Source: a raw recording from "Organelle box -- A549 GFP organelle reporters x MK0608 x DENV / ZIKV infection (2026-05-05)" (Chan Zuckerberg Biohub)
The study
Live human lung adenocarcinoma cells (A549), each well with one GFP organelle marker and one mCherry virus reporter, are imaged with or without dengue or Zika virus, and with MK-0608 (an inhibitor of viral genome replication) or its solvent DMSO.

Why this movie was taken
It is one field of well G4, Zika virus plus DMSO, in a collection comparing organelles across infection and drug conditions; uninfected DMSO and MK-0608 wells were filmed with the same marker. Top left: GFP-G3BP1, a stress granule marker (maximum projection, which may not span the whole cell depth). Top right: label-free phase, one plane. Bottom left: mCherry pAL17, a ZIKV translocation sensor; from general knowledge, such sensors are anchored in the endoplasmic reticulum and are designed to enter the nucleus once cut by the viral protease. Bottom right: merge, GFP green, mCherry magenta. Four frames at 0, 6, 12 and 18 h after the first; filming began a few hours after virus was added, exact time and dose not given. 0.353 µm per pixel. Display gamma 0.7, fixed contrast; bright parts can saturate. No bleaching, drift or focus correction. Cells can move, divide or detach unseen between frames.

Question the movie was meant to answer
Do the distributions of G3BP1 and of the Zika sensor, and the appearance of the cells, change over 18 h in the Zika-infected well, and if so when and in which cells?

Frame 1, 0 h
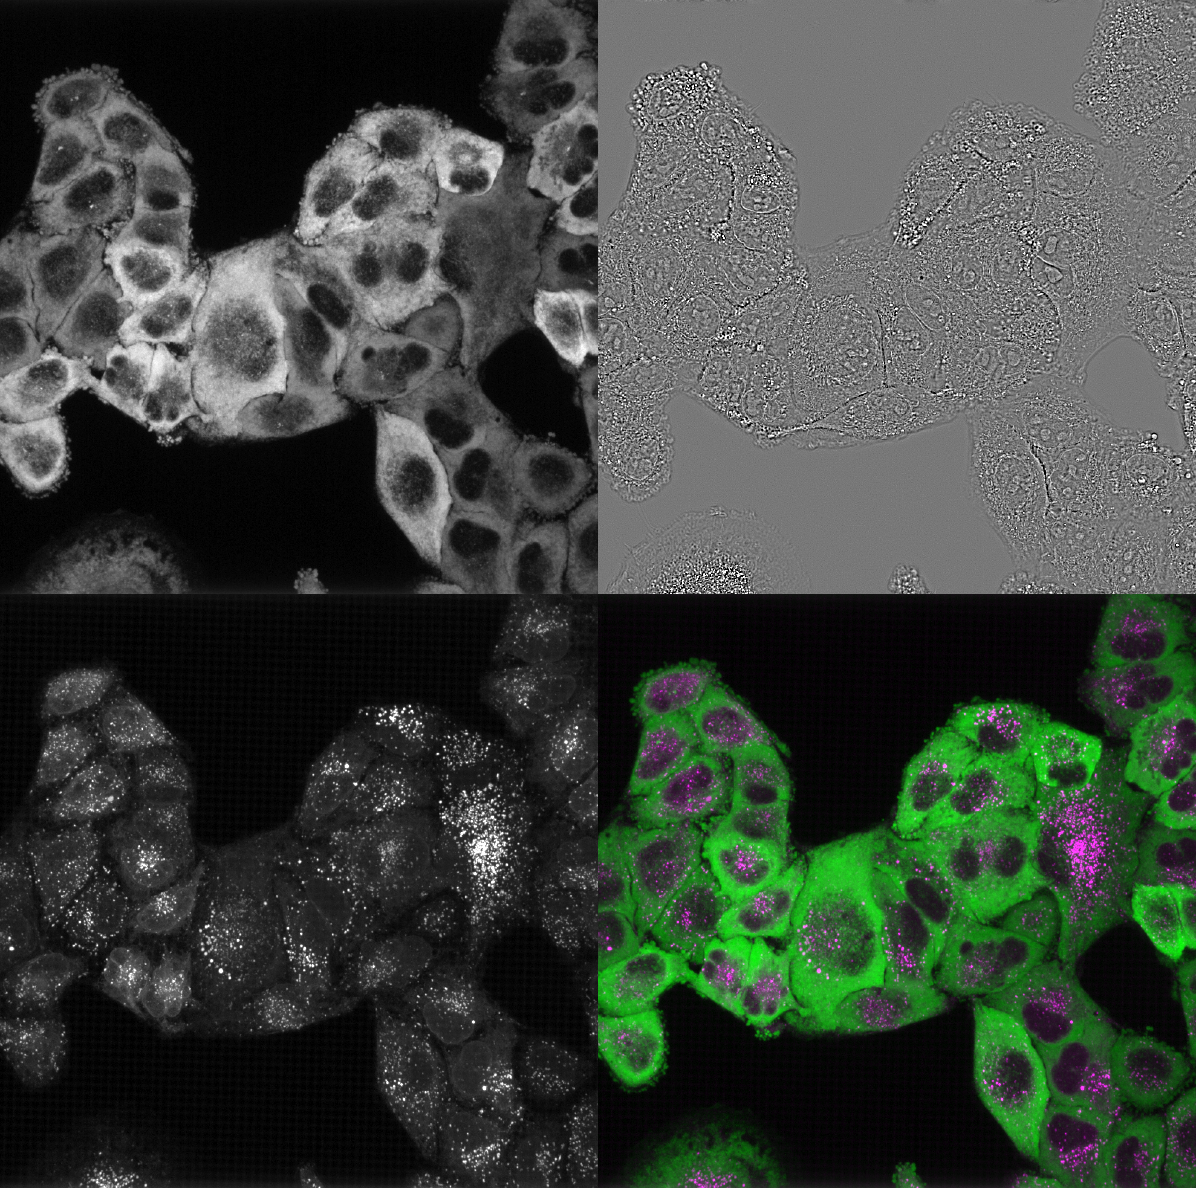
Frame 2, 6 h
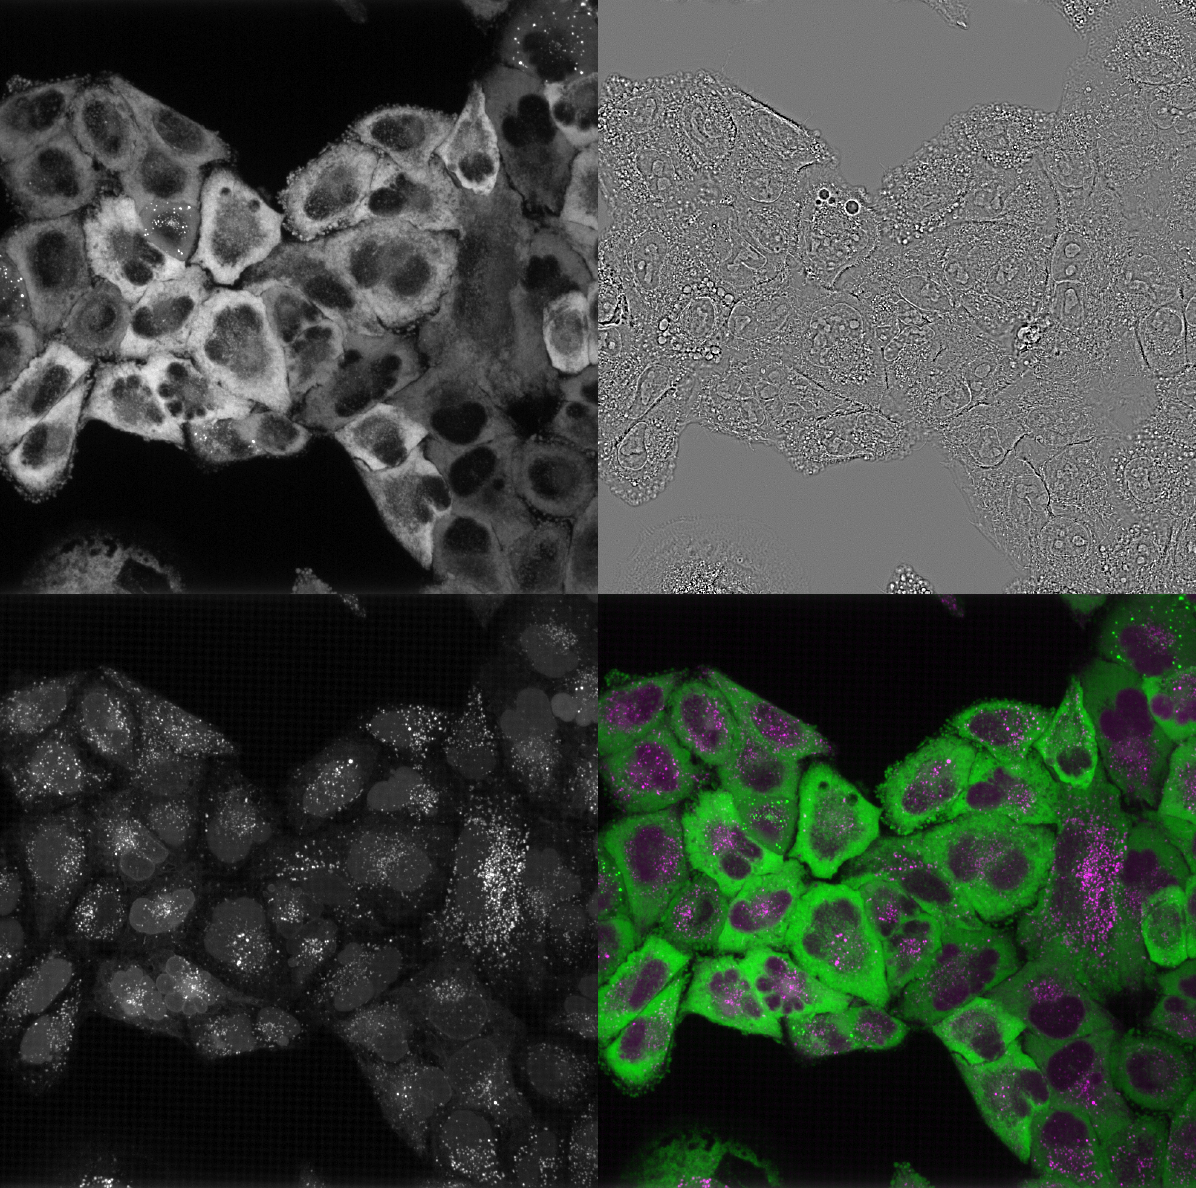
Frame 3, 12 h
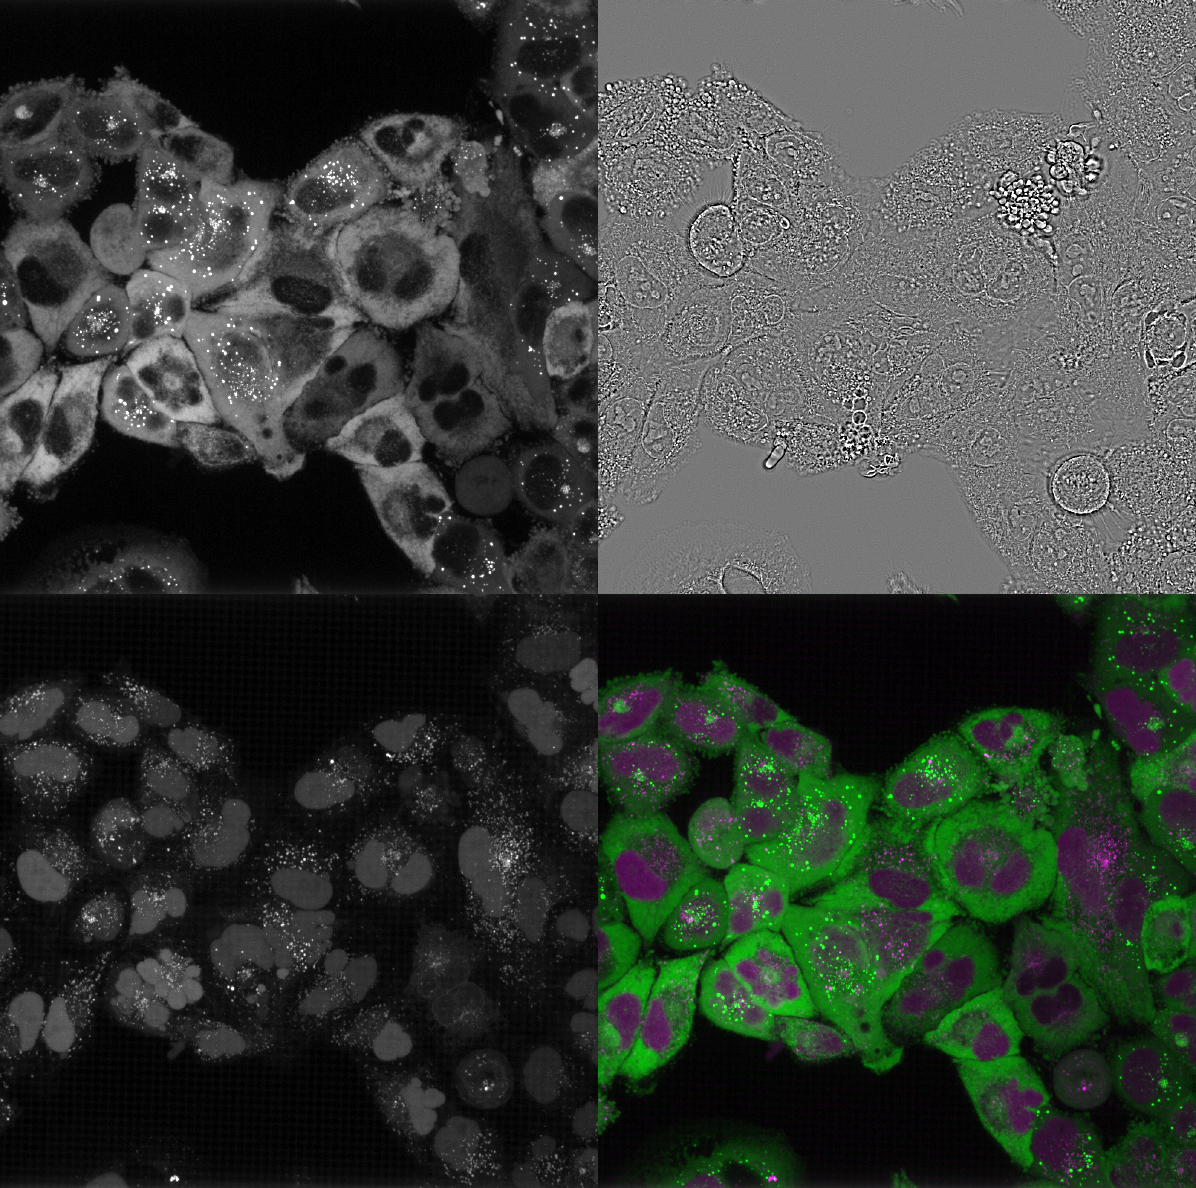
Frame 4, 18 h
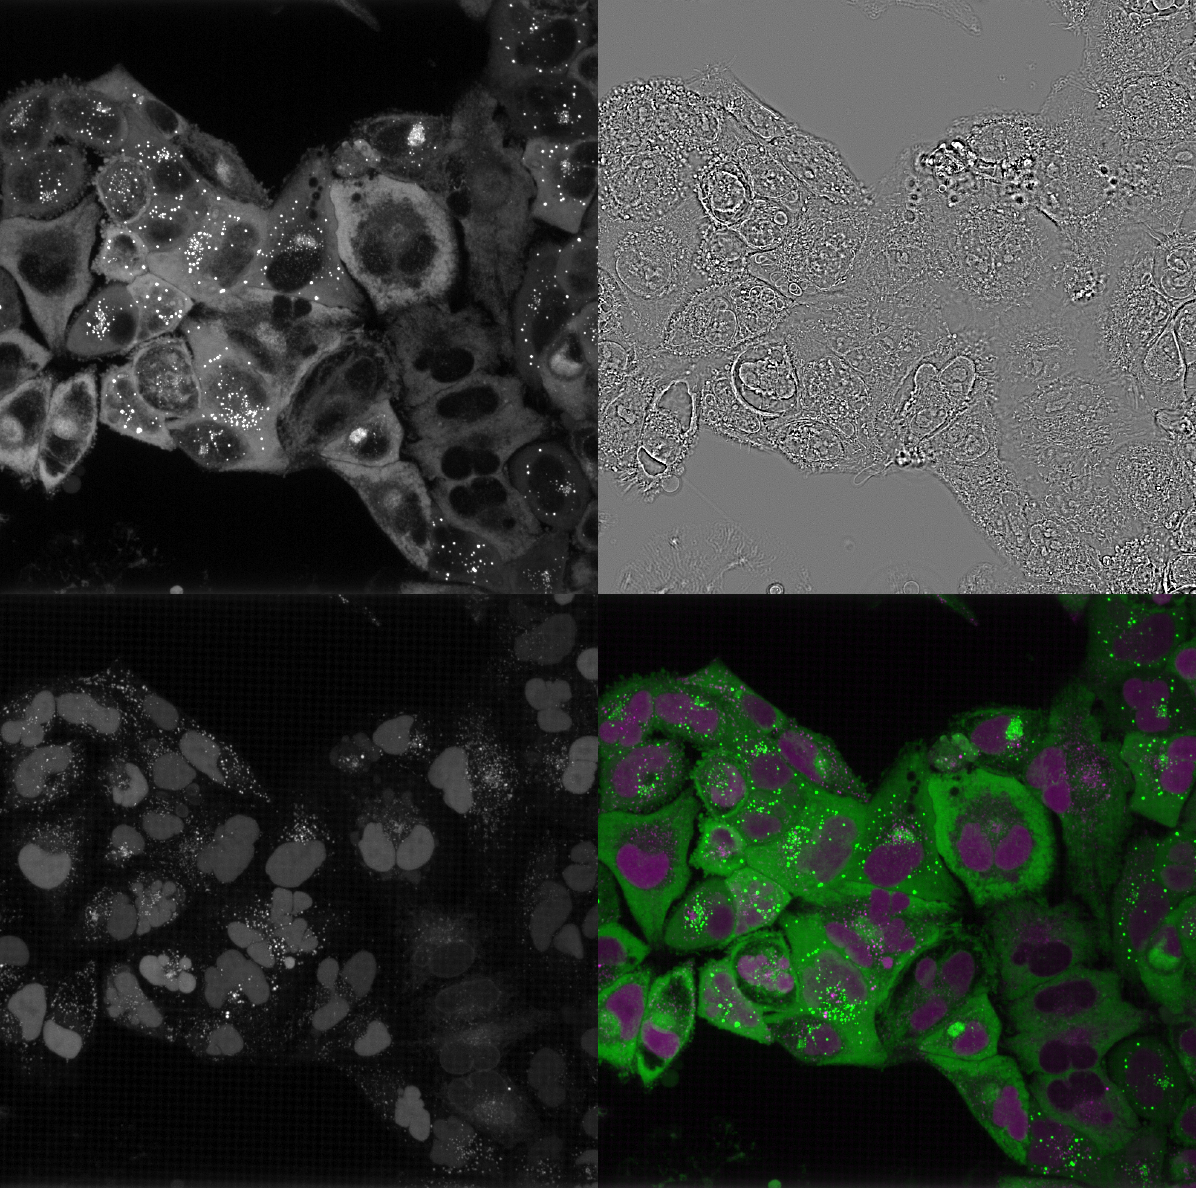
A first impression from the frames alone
A separate G3BP1 route: smooth perinuclear haze, then one dense clump, without visible scattered granules. At 12 h some cells with sensor-filled nuclei keep G3BP1 diffuse apart from a soft, round enrichment beside or cupped by the nucleus. By 18 h two of these cells hold one very bright, compact clump at about that site, and no field of small granules was seen in them in either frame. Other granule-free cells show a haze at 18 h that could be an earlier step. Stress granules usually begin as many scattered foci, so this looks like a different path. G3BP1 might be drawn into a pre-existing perinuclear compartment, such as the ER-derived replication zone or an aggresome, and then condense there. The order is inferred from two cells. A granule phase could have fallen in the 6 h gap, the haze could be cell thickness in the maximum projection, and the notch cell sits beside blebbed remains, so its clump could be engulfed GFP-rich debris.

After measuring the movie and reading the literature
Zika-infected cells gather G3BP1 beside the nucleus
In some cells of one Zika-infected well the stress-granule protein G3BP1 collects in one patch or clump beside the nucleus, but a smooth patch was clearly seen before only 2 of 6 new compact clumps and small granules often accompany them, so a separate route is not shown.

The tests that would establish a separate G3BP1 route cannot be run here: no replication, MTOC or free-GFP marker, no z-planes, no frames inside the 6 h gaps, and no infected MK-0608 well with this marker. What follows is about location and sequence only.

Uninfected A549 cells in two fields keep GFP-G3BP1 diffuse, with at most a tiny dot near the nucleus. In the Zika well this changes mainly between 6 and 12 h: many cells gain scattered granules, others one soft patch beside, or cupped by, the nucleus. By 18 h the two cells named by the first reader each hold one bright juxtanuclear clump, 10x and 6x over background, 31 and 22 µm² at half maximum, barely saturated. Both nuclei are sensor-filled. The clumps are real.

The proposed sequence is weaker. Six cells in the infected fields had a new compact clump at 18 h where no granules were seen at 12 h. A clear patch preceded two, a faint one preceded one (the lower cell), and three had none that I could see. Of 11 granule-free patches noted at 12 h, three became clumps, one a granule cluster, and seven stayed or faded. These are unblinded readings, not rates.

The absence of scattered granules also fails at 18 h. The notch cell has about ten satellites; the lower cell has only a few weak ones, close to background texture. The clumps look grainy, but pixel variation does not separate them from smooth hazes. Across the well, smooth patches, clumps with satellites, and granule clusters form a continuum, and about 20 clusters were already granular at 12 h.

Strictly defined enrichments number 2-12 per infected field at 18 h, against 0 and 1 in two uninfected fields; the count mixes forms and comes from one infected well. The maximum projection could stack granules into an apparent clump or turn thickness into faint haze. It does not easily give a compact 6-10x clump that uninfected fields lack. Engulfed debris is unlikely.

The best reading, by inference, is G3BP1 enrichment in the zone where replication vesicles cluster at the MTOC in A549 cells, with granules forming or gathering there. Merging of granules within the gap is not excluded. ZIKV is known to draw G3BP1 to dsRNA sites in fixed Huh7 cells (PMC6613768), whereas an A549 study found no enrichment in replication organelles. Perinuclear G3BP1 in infection is thus a known kind of event. The live order, patch then clump, was not found in print but rests on two clear cells.

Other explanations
1. Scattered granules formed and merged within the 6 h gap (about 25%; can add to the above). For: satellites; about 20 granule clusters at the same kind of site. Against: smooth patches without granules, some lasting 6 h or more. Not excluded.
2. A distinct granule-free condensation or aggresome route (about 10%). For: field_G_4_7 (526,32) and (95,436) look compact with few granules (CV 0.17, 0.20); (526,32) has 69 saturated pixels, which lowers CV. Against: satellites in the notch cell; hybrids. Not excluded for the lower cell, whose satellites are few.
3. Maximum projection. It could stack granules from different depths into one apparent clump, and thickness could give faint haze. It does not readily explain a compact 5-10x clump, or its absence in uninfected fields; without z-planes or free GFP it cannot be excluded for faint patches. At 6 h a hand-placed disc beside the notch nucleus was already brighter than its ring (104 vs 70), so part of that haze could be ordinary cytoplasm.
4. Engulfed debris (under 5%). The notch cell lies by blebbing remains, but its clump fills the place of its own 12 h patch; the lower cell's clump is apart from debris.
5. Sensor bleed-through: unlikely; bright sensor puncta at 0 h have no GFP counterpart.
6. Saturation, focus, drift: few saturated pixels in index clumps; no such rise in uninfected fields.

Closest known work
Nearest: PMC6613768 (opened): ZIKV in Huh7, fixed at 1 day; G3BP1 diffuse in mock, strongly colocalised with dsRNA, also with E protein, and co-fractionated with replication complexes. Same: G3BP1 moves to sites of infection. Differs: fixed, other cell line, no time order. The caption of Fig. 5 suggests the nearest picture, not seen. Left as new: only the live single-cell order, patch then clump, in 2 clear cells.
PMC13288479 (opened): ZIKV/WNV in A549; replication vesicles gather on one side of the nucleus at the MTOC as an aggresome with vimentin cage; G3BP1 granules shown for WNV. G3BP1 in the aggresome is not reported in the passages read.
PMC10830107 (opened): ZIKV in RNase L-knockout A549 at 24 h; 10% of cells with canonical granules, viral RNA depleted from them, G3BP1 NOT enriched in replication organelles. Conflicts with the replication-zone reading.
PMC10754076 (opened): live ZIKV imaging; ER clusters converge into perinuclear main replication compartments (50-300 µm²). Large hazes here (55-74 µm²) fit; dense clumps (18-38 µm²) are smaller.
PMC5531678 (opened): ZIKV recruits TIAR to perinuclear viral RNA; cites JEV capsid sequestering G3BP1 perinuclearly.
PMC12282152 (opened): an arterivirus draws G3BP1 to replication foci that are not true stress granules; different virus.
PMC3216988 (abstract only): ordinary stress granules coalesce near the nucleus, supporting rival 1.

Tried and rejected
A first blob detector and a median-ratio clump detector were rejected: both flagged cytoplasm slivers and cell edges in every frame, including 0 h. A stricter one separated infected from uninfected fields and recovered visible clumps, with edge false positives left. A low-threshold granule count gave ~400 hits in uninfected fields; its filter for granule-free patches (7 of 89) was not used as a rate, nor are the hand counts a rate. Hand-placed discs missed the notch haze by several pixels at 12 h (45 vs ring median 54) and found the lower site dimmer than its ring (52 vs 68), so neither gives numerical support for a 12 h enrichment; for the notch I rely on the images. An earlier idea of 'clump first, scatter later' rests on two cells that could equally show cluster loosening, and was dropped as the novel case. Searches for live G3BP1 imaging in ZIKV infection found no movie with this sequence.

